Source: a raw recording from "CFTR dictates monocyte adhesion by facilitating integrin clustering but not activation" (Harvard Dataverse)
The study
The authors ask what the chloride channel CFTR, mutated in cystic fibrosis, does in monocyte adhesion through integrins. The flow-chamber recordings cover three experiment days, with or without the chemokine CCL2 and with 0, 10 or 50 µM CFTR inhibitor.

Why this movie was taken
It is one recording of that comparison, with CCL2 and 10 µM CFTR inhibitor (compound and timing not recorded). 'Rolling' names the assay, not the behaviour of each cell. The cell source is not recorded; other folders use human blood monocytes. The paper describes a chamber coated with P-selectin and ICAM-1. Greyscale is transmitted light with DIC-like relief; nothing is fluorescent, so integrins cannot be seen. Dark bands at top and bottom appear to be channel walls. Flow runs right to left (inferred). Single field, 512 x 512 px, about 0.97 µm per pixel (inferred). 200 frames, 0.3 s apart, 0 to 59.7 s, every third raw frame; frame rate from the authors' sheets. No addition during the movie is recorded. Shear stress and time since flow began are unknown; cell density differs between fields.

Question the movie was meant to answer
How do monocytes given CCL2 and 10 µM CFTR inhibitor move along, or stay on, the coated surface under flow?

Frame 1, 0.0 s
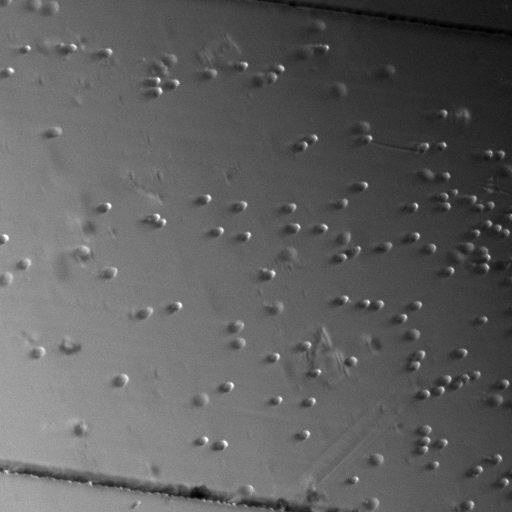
The system is a population of monocytes meeting an artificial vessel wall under flow. In this kind of assay, P-selectin on the wall binds PSGL-1 on the cells through fast, force-bearing bonds that slow them and let them roll. CCL2, acting through its receptor CCR2, can then switch β2 integrins (LFA-1, Mac-1), and also α4β1 (PMC3656870), toward high affinity; of these, the β2 integrins can grip the ICAM-1 coating and turn rolling into arrest. The experiment asks whether blocking CFTR, a chloride channel, shifts that balance, but without a paired recording this field alone cannot show the inhibitor's effect.

At the start, roughly 130 monocytes already lie at or near the coated surface, about two thirds of them sharply focused and therefore probably close to it. These are compact and rounded, without the flattened outline of spread or crawling cells. The softer cells either sit off the focal plane or have flattened and lost relief. Cells are denser toward the inferred upstream side, often in pairs or short strings, which could reflect cells capturing one another or simply uneven seeding. A single frame cannot separate rolling from arrest; displacement over the next seconds will.

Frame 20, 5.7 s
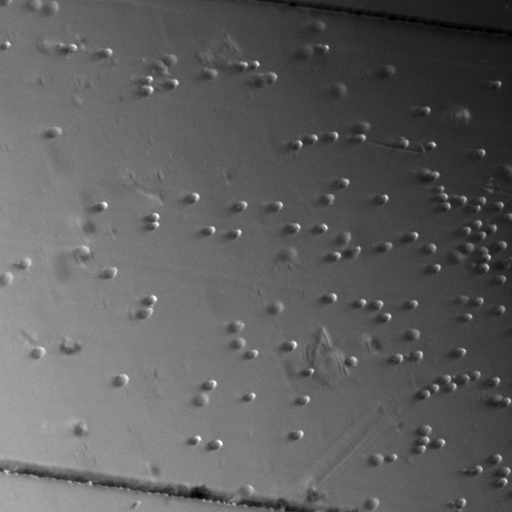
Flow is now pushing many monocytes slowly along the wall while others hold, so the population is split between rolling-type travel and arrest. All the movers shift the same way, supporting the inferred flow direction, and most cover only about 6–16 µm in 5.7 s (roughly 1–3 µm/s). That slow pace fits wall bonds, probably P-selectin–PSGL-1, breaking and re-forming, although rotation is not resolved. Neighbours in the same stream stay put or slip past one another, so the difference lies in each cell's grip, perhaps its integrin activation. Most of the soft cells do not move at all, so they are attached to some surface rather than drifting past.

Attachment is also reversible. One monocyte carrying a small partner travels at about 13 µm/s, then disappears between 5.1 and 5.4 s, probably released into the flow. Another appears between 4.5 and 4.8 s, about 20 µm downstream of a slowly creeping cell, and then creeps slowly itself, consistent with fresh capture.

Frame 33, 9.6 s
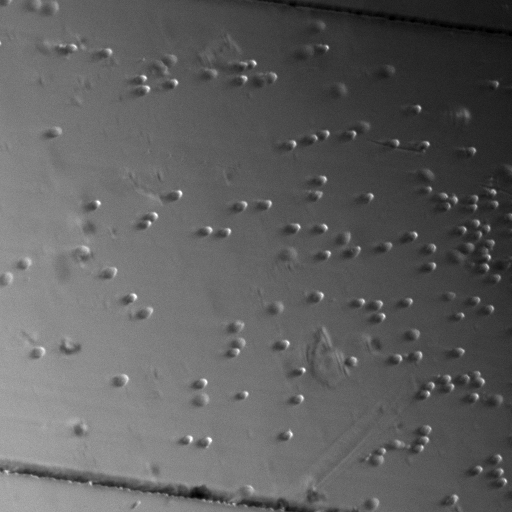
The monocytes keep rolling slowly past arrested neighbours, and the movers do not settle collectively: most of them go another 5–11 µm in 3.9 s (about 1–3 µm/s), the fastest 20 µm or more, still downstream. Travel is uneven. One leading central cell moves roughly 7 µm in the first 0.6 s, then only about 10 µm in the next 3.3 s, as expected if few bonds carry the load and each rupture lets the cell lurch until others catch it. This is probably selectin rolling, although brief integrin bonds could also brake it.

Grip differs even between touching cells: in a close pair, one monocyte slides about 19 µm away while its partner stays fixed. Elsewhere, movers close on held cells, tightening strings, so collisions could build some clusters without direct cell-to-cell capture. Several isolated monocytes have now held for 9.6 s, consistent with integrin–ICAM-1 arrest despite the inhibitor, though nonspecific sticking would look alike.

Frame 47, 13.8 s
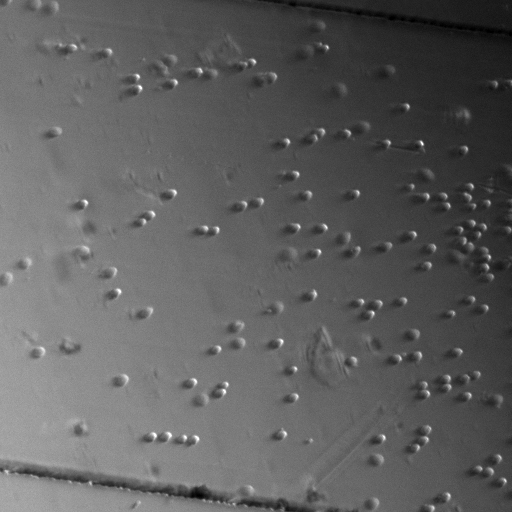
The wall is now recruiting fresh monocytes, and it does so just downstream of cells already attached. Between 11.1 and 11.7 s, two monocytes appear directly ahead of the slow pair near the lower wall, making a string of four. Another appears beside a lone cell between 10.2 and 11.1 s. This fits secondary capture: a flowing leukocyte touches an adherent one, slows, and tethers to the wall just beyond it, which in human monocytes depends on L-selectin–PSGL-1 contacts (PMC6527602). The contact itself falls between frames, so disturbed flow or chance landing remains possible. It does strengthen direct capture over collision alone as a source of the strings.

The two newcomers then travel about 7–11 µm in 2.1 s, faster than the pair behind them, so they are probably rolling rather than arrested. Established rollers continue at about 1–4 µm/s. Several isolated monocytes have held for 13.8 s, so arrest is stable in some cells despite the inhibitor.

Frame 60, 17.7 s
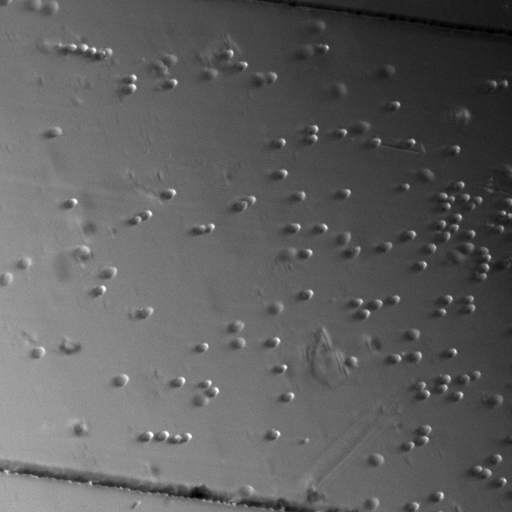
Attachment at the wall is turning over, with captures, releases and braking side by side. Near the upper wall, new arrivals bridge the gap between a held pair and a cell upstream; by 15.6 s they form a beaded string of about five, whose rear then closes up by about 10 µm. Farther upstream, a monocyte appears just ahead of an attached cell between 14.4 and 15.0 s. Both events extend the pattern expected of secondary capture, though a sharp cell upstream of the string leaves as it forms, so redistribution may contribute.

The opposite also happens: one monocyte just downstream of the dense upstream group creeps about 6 µm at roughly 2–3 µm/s and is gone by 16.8 s. Slow creeping is therefore not firm arrest.

The two earlier newcomers in the lower string slow from about 4 to under 1 µm/s, perhaps because integrins engage or more selectin bonds form. Most other rollers continue at 1–3 µm/s, and the long-held cells still hold.

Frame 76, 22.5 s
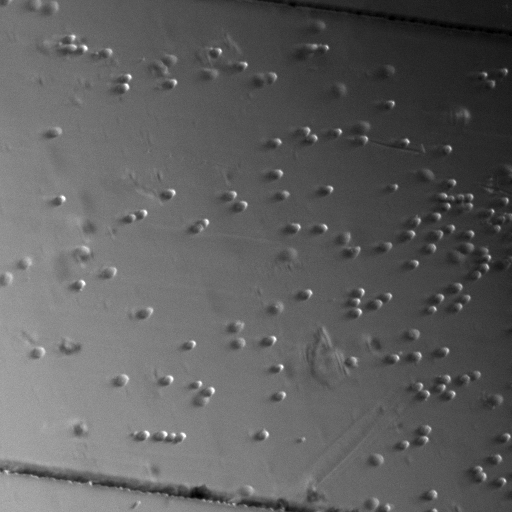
The monocytes keep exchanging between flow and wall, and neighbours hinder one another without necessarily locking together. In the central pair, the rear monocyte slides around its held partner and moves ahead, about 20 µm in 4.8 s. The contact is therefore easily sheared, and firm hold probably depends on each cell's own wall bonds. Two other monocytes leave the dense upstream group at about 5 µm/s, one quite steadily, as expected of rolling.

Recruitment continues: a monocyte joins the front of a group of four between 20.1 and 21.0 s, again fitting secondary capture. Yet strings are fragile. The upper string of five loosens to about four cells, one now lying beside it.

A slow central cell creeps about 7 µm, then vanishes between 21.9 and 22.5 s, probably released, so slow adhesion can still fail. The braked cells in the lower string still creep at under about 1 µm/s, so they have not fully arrested, while several isolated monocytes have now held for 22.5 s.

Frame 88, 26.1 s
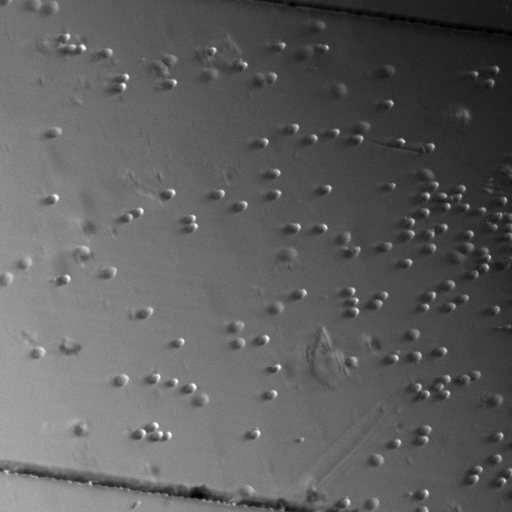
Crowded monocytes are now getting past obstacles by breaking free, passing a neighbour and gripping the wall again. In the lower string, the rear monocyte seems to lose its hold after 24.3 s. It goes out of focus at 24.9 s, probably riding up over its neighbours, and by 25.5 s a sharp cell sits beside the middle of the string. The count stays at four, favouring this over a newcomer, although a swap is possible. The others still creep at only about 1 µm/s, so their own wall bonds probably survive the contact.

Just upstream, a monocyte creeping at about 1 µm/s beside a fixed, blurred cell breaks away at about 24.3 s. It covers roughly 13 µm in 0.9 s, over half of that in the last 0.3 s, then slows to about 1–2 µm/s, as if new bonds, probably selectin, catch it.

The dense upstream group is loosening, with its leaders moving off at about 5 µm/s. Several isolated monocytes have still held for 26.1 s, so stable arrest persists alongside this rolling despite the inhibitor.

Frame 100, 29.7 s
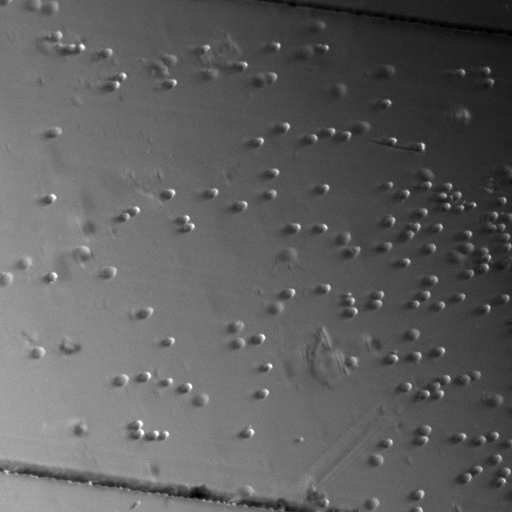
Individual monocytes are losing their grip and being caught again, with a fast slip followed by a slow creep. At the downstream edge of the dense region, the uppermost of three stacked cells breaks away and covers about 17 µm within 0.6 s. It then creeps only about 5 µm in the next 3 s, while the two below it hardly move. A cell this briefly free probably stays near the wall, where fresh selectin bonds can brake it; the drop to under 2 µm/s could also involve integrins. Near the fixed, blurred cell farther up, another monocyte is almost still until about 29.1 s, then starts to slide.

In the lower string, the cell now beside its neighbours travels about 15 µm and draws level with the leader while the rest creep 2–4 µm, confirming that contact does not lock them together.

Near the lower upstream edge, two extra monocytes now lie just downstream of an attached cell, again fitting secondary capture. Several isolated monocytes still hold after 29.7 s, so arrest persists.

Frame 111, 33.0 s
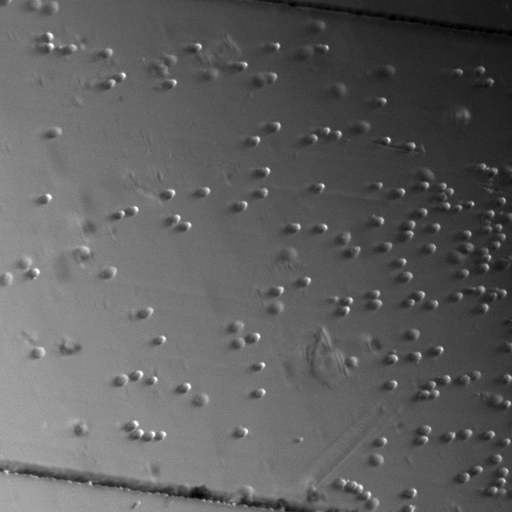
The wall is now gaining monocytes in clusters as well as singly. Near the lower wall, about four sharp cells appear between 32.4 and 33.0 s, forming a string just downstream of a fixed, blurred cell. So many arriving within 0.6 s suggests that a linked group landed or that the first cell caught rapidly snared others; whether they stay attached is not yet known. At the upstream edge, two or three more join an attached cell between 31.2 and 31.8 s, again fitting secondary capture.

Neighbouring cells show two kinds of travel. One monocyte leaving the dense region rolls fairly steadily, about 24 µm in 3.3 s, as expected if selectin bonds are replaced as fast as they break. Just downstream, another creeps only about 8 µm until 32.4 s, then slips roughly 12 µm by 33.0 s, probably because a few load-bearing bonds fail together. Its slow creep was therefore not firm arrest, yet several isolated monocytes still hold at 33.0 s.

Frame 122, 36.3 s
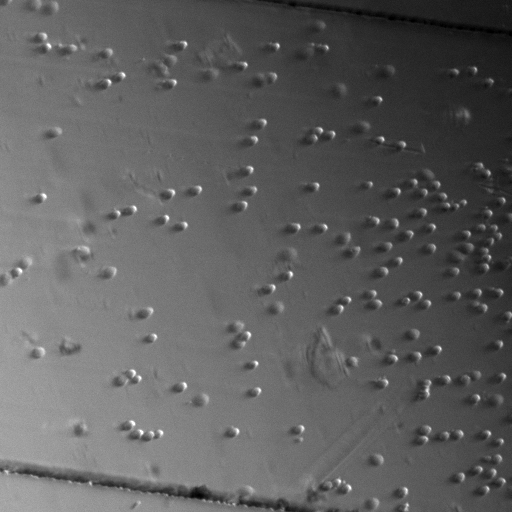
The landed cluster turns out to roll first and then brake: at least three of its monocytes bunch together, leave the fixed, blurred cell behind and travel about 15 µm by 34.5 s (about 8 µm/s), but cover only 1–2 µm from then to 36.3 s. Their first wall bonds, probably selectin, slowed them without anchoring them; more bonds, integrins or the marked surface just ahead could explain the stop, and it is too early to call it arrest.

Some apparent recruitment is probably recapture. A monocyte beside another blurred cell creeps until 35.7 s and is gone by 36.3 s, when one appears about 75 µm downstream on the same flow line, beside a small particle. The simplest reading is one cell breaking free and being caught again, though a separate release and landing remain possible.

In the lower string, the two middle monocytes are now almost still while the leader advances about 4 µm, as expected if integrins are adding to selectin bonds, although neighbours could shelter them from flow. Elsewhere, a monocyte rolls fairly steadily for about 24 µm past a slower neighbour. Several isolated cells still hold despite the inhibitor.

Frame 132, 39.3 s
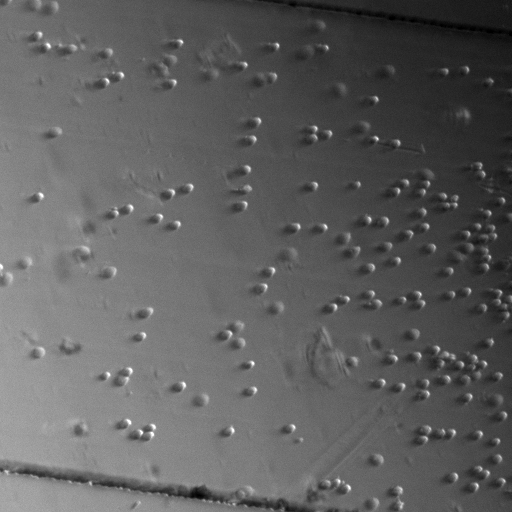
A preformed clump of monocytes is landing and being pulled apart by the wall. Roughly eight cells, absent at 37.2 s, arrive packed together at 37.8 s beside attached cells in the lower upstream region. Their front advances at about 40 µm/s, then slows to about 10 µm/s by 39.3 s, while the rear lags and the clump lengthens from about 30 to over 50 µm. Cells at the rear have probably formed wall bonds, likely through selectin, while flow carries the front onward and strains the cell–cell contacts. Simultaneous arrival favours a linked group over serial capture, although contact with attached cells may have helped stop it. Two attached cells alongside stay put.

In the lower string, the rear monocyte slides about 10 µm to lie beside its neighbour, yet the middle pair does not move. Losing their upstream neighbour without moving weakens the sheltering explanation and favours firm, probably integrin-mediated grip despite the inhibitor.

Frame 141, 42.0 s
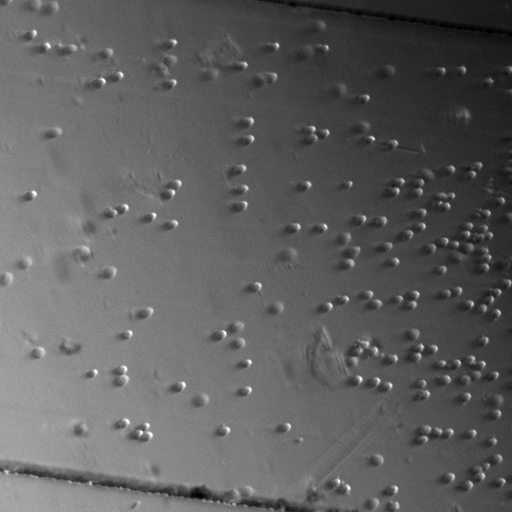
The clump of monocytes now breaks apart because its cells grip the wall unequally. Between 39.3 and 39.6 s its front half tears free while several cells behind stay near the attached ones. The freed group stretches again: about two cells stop beside an already attached monocyte and barely move from 40.8 to 42.0 s, while the leaders cover roughly 60 µm in 1.5 s (about 40 µm/s). The leaders then slow to below 10 µm/s as they crowd against the fixed, blurred cell. That cell could be a physical obstacle or a site of cell-to-cell capture; new selectin bonds to the wall would also brake them. Contacts within the clump are therefore weak enough for flow to break.

In mid-channel, the upper of two neighbouring monocytes creeps about 10 µm, then vanishes between 41.4 and 42.0 s, probably released. Two monocytes appear just downstream of the dense group by 41.1 s, again fitting secondary capture. In the lower string, the middle pair still holds, supporting firm grip.

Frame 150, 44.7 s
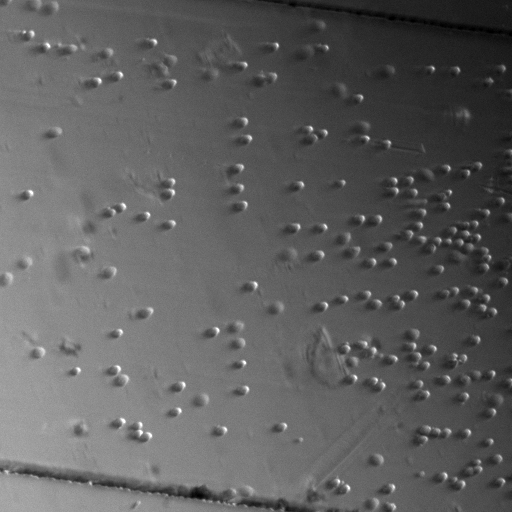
The dense upstream group is now loosening as well: a packed knot of monocytes fans out after 43.2 s. Its front advances about 20 µm by 43.8 s, then slows as the cells spread into the attached row ahead. As in the earlier clump, unequal wall bonds, probably selectin, may hold some cells while flow pulls others forward. The clump against the fixed, blurred cell is more stable, with one leader edging about 10 µm ahead while most stay, so that cell still acts as an obstacle or capture site.

Recruitment takes two forms between 43.2 and 43.8 s. One monocyte appears just downstream of an attached cell, fitting secondary capture. Another lands roughly 25 µm to the side of its nearest held neighbour and barely moves by 44.7 s, suggesting direct capture by the wall; it is too early to call this arrest.

One monocyte leaving a stack rolls about 29 µm, slowing from roughly 15 to 9 µm/s. The lower string's middle pair and several isolated cells still hold despite the inhibitor.

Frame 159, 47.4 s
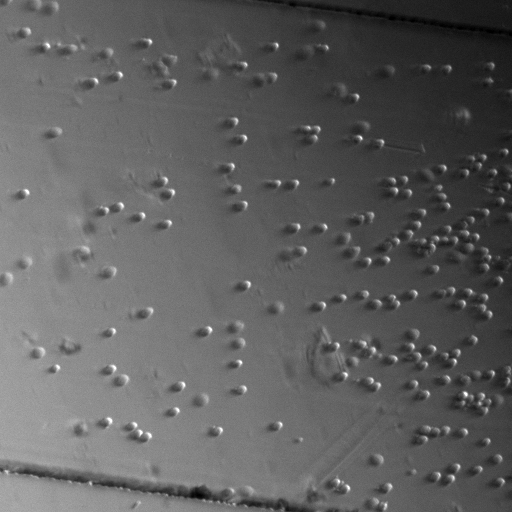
The upstream wall is receiving another clump of monocytes and retaining it unevenly. A group blurred at 45.6 s, probably riding over attached cells, comes into focus among them by 46.5 s. It pauses until 46.8 s, then loosens, leaving a smaller packed knot about 15 µm farther on at 47.4 s. Neighbours and selectin bonds could both brake it; the other cells either dispersed among the attached ones or were swept off unseen. A second clump of about eight enters after 46.5 s and reaches attached monocytes nearer the lower wall by 47.4 s, too recently to judge its hold.

Single recruitment also continues. By 45.0 s a monocyte appears just ahead of a slow mid-channel cell, then pulls about 10 µm away at roughly 4 µm/s, fitting secondary capture followed by rolling.

In the lower string, the leader travels about 13 µm while the rearmost two cells barely move, so firm grip and rolling still coexist under the inhibitor.

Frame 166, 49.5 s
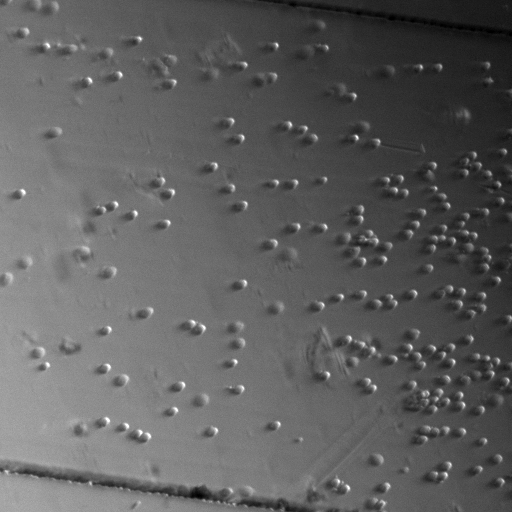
Both landed clumps now advance in stick-slip fashion, as their grip builds against attached cells and then fails. The lower clump's front covers only about 6 µm by 48.0 s and lunges about 30 µm by 48.6 s. It stalls among attached monocytes, then slips again, and the clump stretches from about 30 to 55 µm. The upper knot likewise pauses beside attached cells, then jumps roughly 25 µm between 49.2 and 49.5 s and reaches a mostly blurred, fixed group. Collision and new selectin bonds could each cause these stalls.

A monocyte that had been creeping onto the surface flaw disappears between 48.9 and 49.2 s, just as one appears about 130 µm downstream on nearly the same flow line, close to an attached cell. This could be release followed by recapture, in which case apparent recruitment is partly recycling; separate events remain possible. Another monocyte slips about 20 µm in 0.6 s just past a held neighbour, then slows to about 5 µm/s.

In the lower string, the rearmost pair still holds despite the inhibitor.

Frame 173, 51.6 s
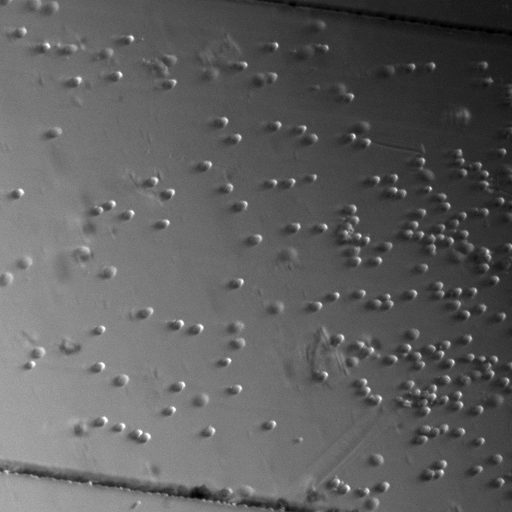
The two landed clumps now behave differently: one settles among attached neighbours while the other sheds a cell. The upper knot covers about 11 µm by 50.4 s but only about 6 µm more by 51.6 s, packing against the fixed, blurred cell and the monocytes around it. Obstruction and accumulating selectin bonds could both explain this braking, and it is too early to call it integrin arrest.

The lower clump mostly stays put. One monocyte at its front pulls ahead around 51.0 s, speeds up to roughly 30 µm/s and lies just behind an attached pair by 51.6 s. This apparent recruit therefore probably came from the clump rather than from free flow, so some string growth is redistribution along the wall.

Elsewhere, cells leave nearby partners: one monocyte rolls about 10 µm while the neighbour just behind it moves only about 1 µm and a third does not move, again pointing to unequal wall bonds. The lower string's rearmost pair still holds despite the inhibitor.

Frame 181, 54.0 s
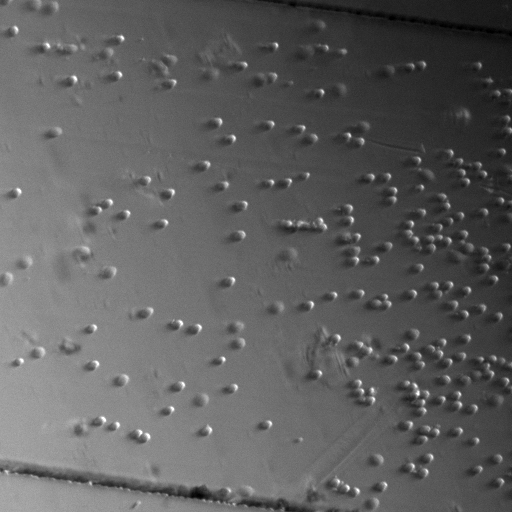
The upper knot did not settle. New cells arrive at its rear by 51.9 s, and between 52.5 and 52.8 s most of it tears free of the fixed, blurred cell. Its front jumps about 40 µm (over 100 µm/s), then creeps only about 6–10 µm by 54.0 s. The added cells may have increased drag until the few load-bearing bonds failed. The clump stops around two monocytes that have not shifted since the recording began and is drawn into a chain along the flow, as if cell–cell contacts hold its tail while flow pulls its front. Those two firmly held cells, perhaps with new selectin bonds, act as the brake, so the earlier stall was not integrin arrest of the clump.

The lower clump sheds a smaller group that slows against the attached cells ahead, another case of redistribution along the wall. Its bright beads are smaller than the monocytes, so it may include platelets or cell fragments. Near the upper wall, a monocyte creeps slowly beside a blurred cell until 53.7 s, then slips over 20 µm in 0.3 s. The lower string's rearmost pair still holds despite the inhibitor.

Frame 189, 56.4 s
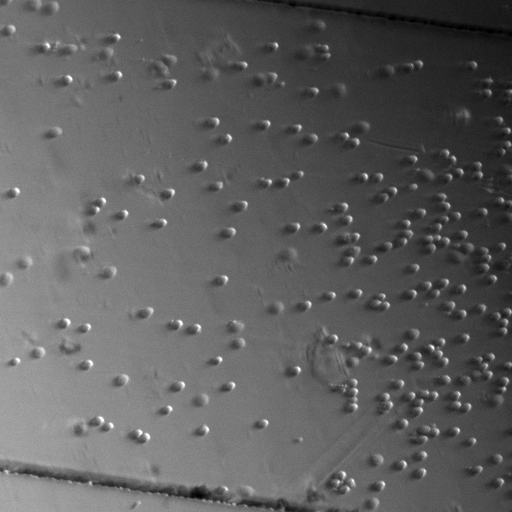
The upper clump loses the wall altogether, while the two long-held monocytes it had stopped around stay behind. Between 54.0 and 54.3 s the chain is swept out of view, and those two lie exactly where they were before it struck and do not move to 56.4 s. They had already held for over 50 s, and their grip, most simply integrin arrest, resists the added pull of the whole chain. Their wall bonds therefore outlast their contacts with the clump, whose own braking was only temporary.

The lower clump instead loosens among attached neighbours by 54.9 s into mostly separate cells. Sharing the load across more individual wall contacts, with less drag per group, could explain why these stay.

Recruitment continues. A small group reaches the upstream edge by 54.9 s and largely remains. A monocyte appears about 20 µm ahead of a slow downstream cell between 55.5 and 56.1 s, fitting secondary capture, though recapture is possible. The string near the lower wall becomes a compact rosette by 56.4 s, apparently with added cells.

One monocyte rolls about 20 µm off the surface flaw (8 µm/s), while the lower string's rearmost pair still holds despite the inhibitor.

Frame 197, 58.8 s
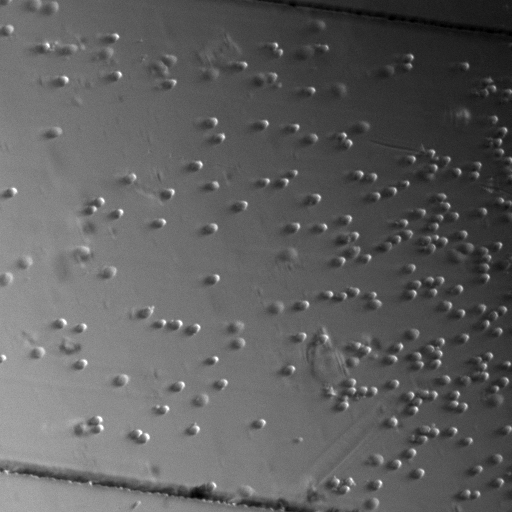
The monocytes keep trading places along the wall, and most apparent recruitment here is cells changing neighbours. Beside the surface flaw, a small group slips about 22 µm between 56.7 and 57.3 s and stops against a held stack, then creeps only a few micrometres by 58.8 s. In the central cluster, one monocyte tears away over the same interval, meets the isolated cell ahead and passes it, about 32 µm in 2.1 s. New selectin bonds probably slow both, but only the first also has a stack in its way.

Near the upper wall, this exchange can be followed directly: one member of a pair lets go after 56.4 s, slides past a blurred cell at 57.0–57.3 s and by 57.6 s has stopped beside a held cell about 45 µm downstream. A loss and a gain are here the same cell, which never leaves the wall region. By 57.3 s another appears just ahead of a held mid-channel pair and stays close, fitting secondary capture.

The lower-wall rosette loosens, so that packing was transient. The lower string's rearmost pair still holds, consistent with integrin arrest despite the inhibitor, though nonspecific sticking remains possible.

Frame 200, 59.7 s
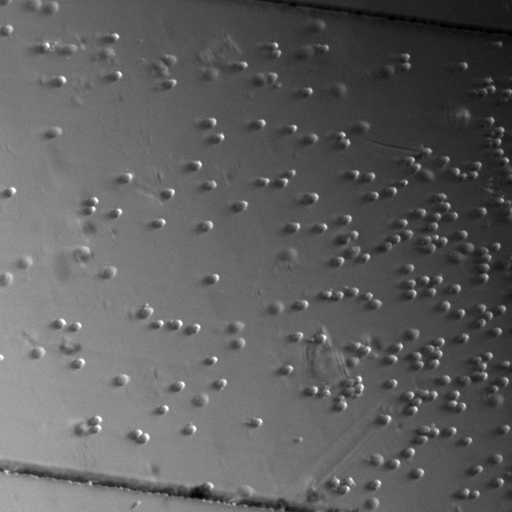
The monocytes end the recording still divided between firm hold and weak, renewable grip. Below the surface flaw, the small group that had stopped against the held stack shifts again: one monocyte lies ahead of the stack by 59.4 s, probably freed from it, while its rear packs forward about 10 µm. That stop was therefore only braking. In the dense region, a monocyte slips about 14 µm from a blurred cell that stays put, and another appears just ahead of a held neighbour between 59.1 and 59.4 s, fitting secondary capture or local redistribution.

Farther downstream, the upper cell of a pair slides about 6 µm while its partner moves under 1 µm, again showing unequal wall bonds. The lower string's rearmost pair holds while the cells ahead still creep. Stable arrest, probably through integrins, thus coexists with rolling under 10 µM inhibitor, but whether CFTR inhibition altered that balance needs the paired recordings.

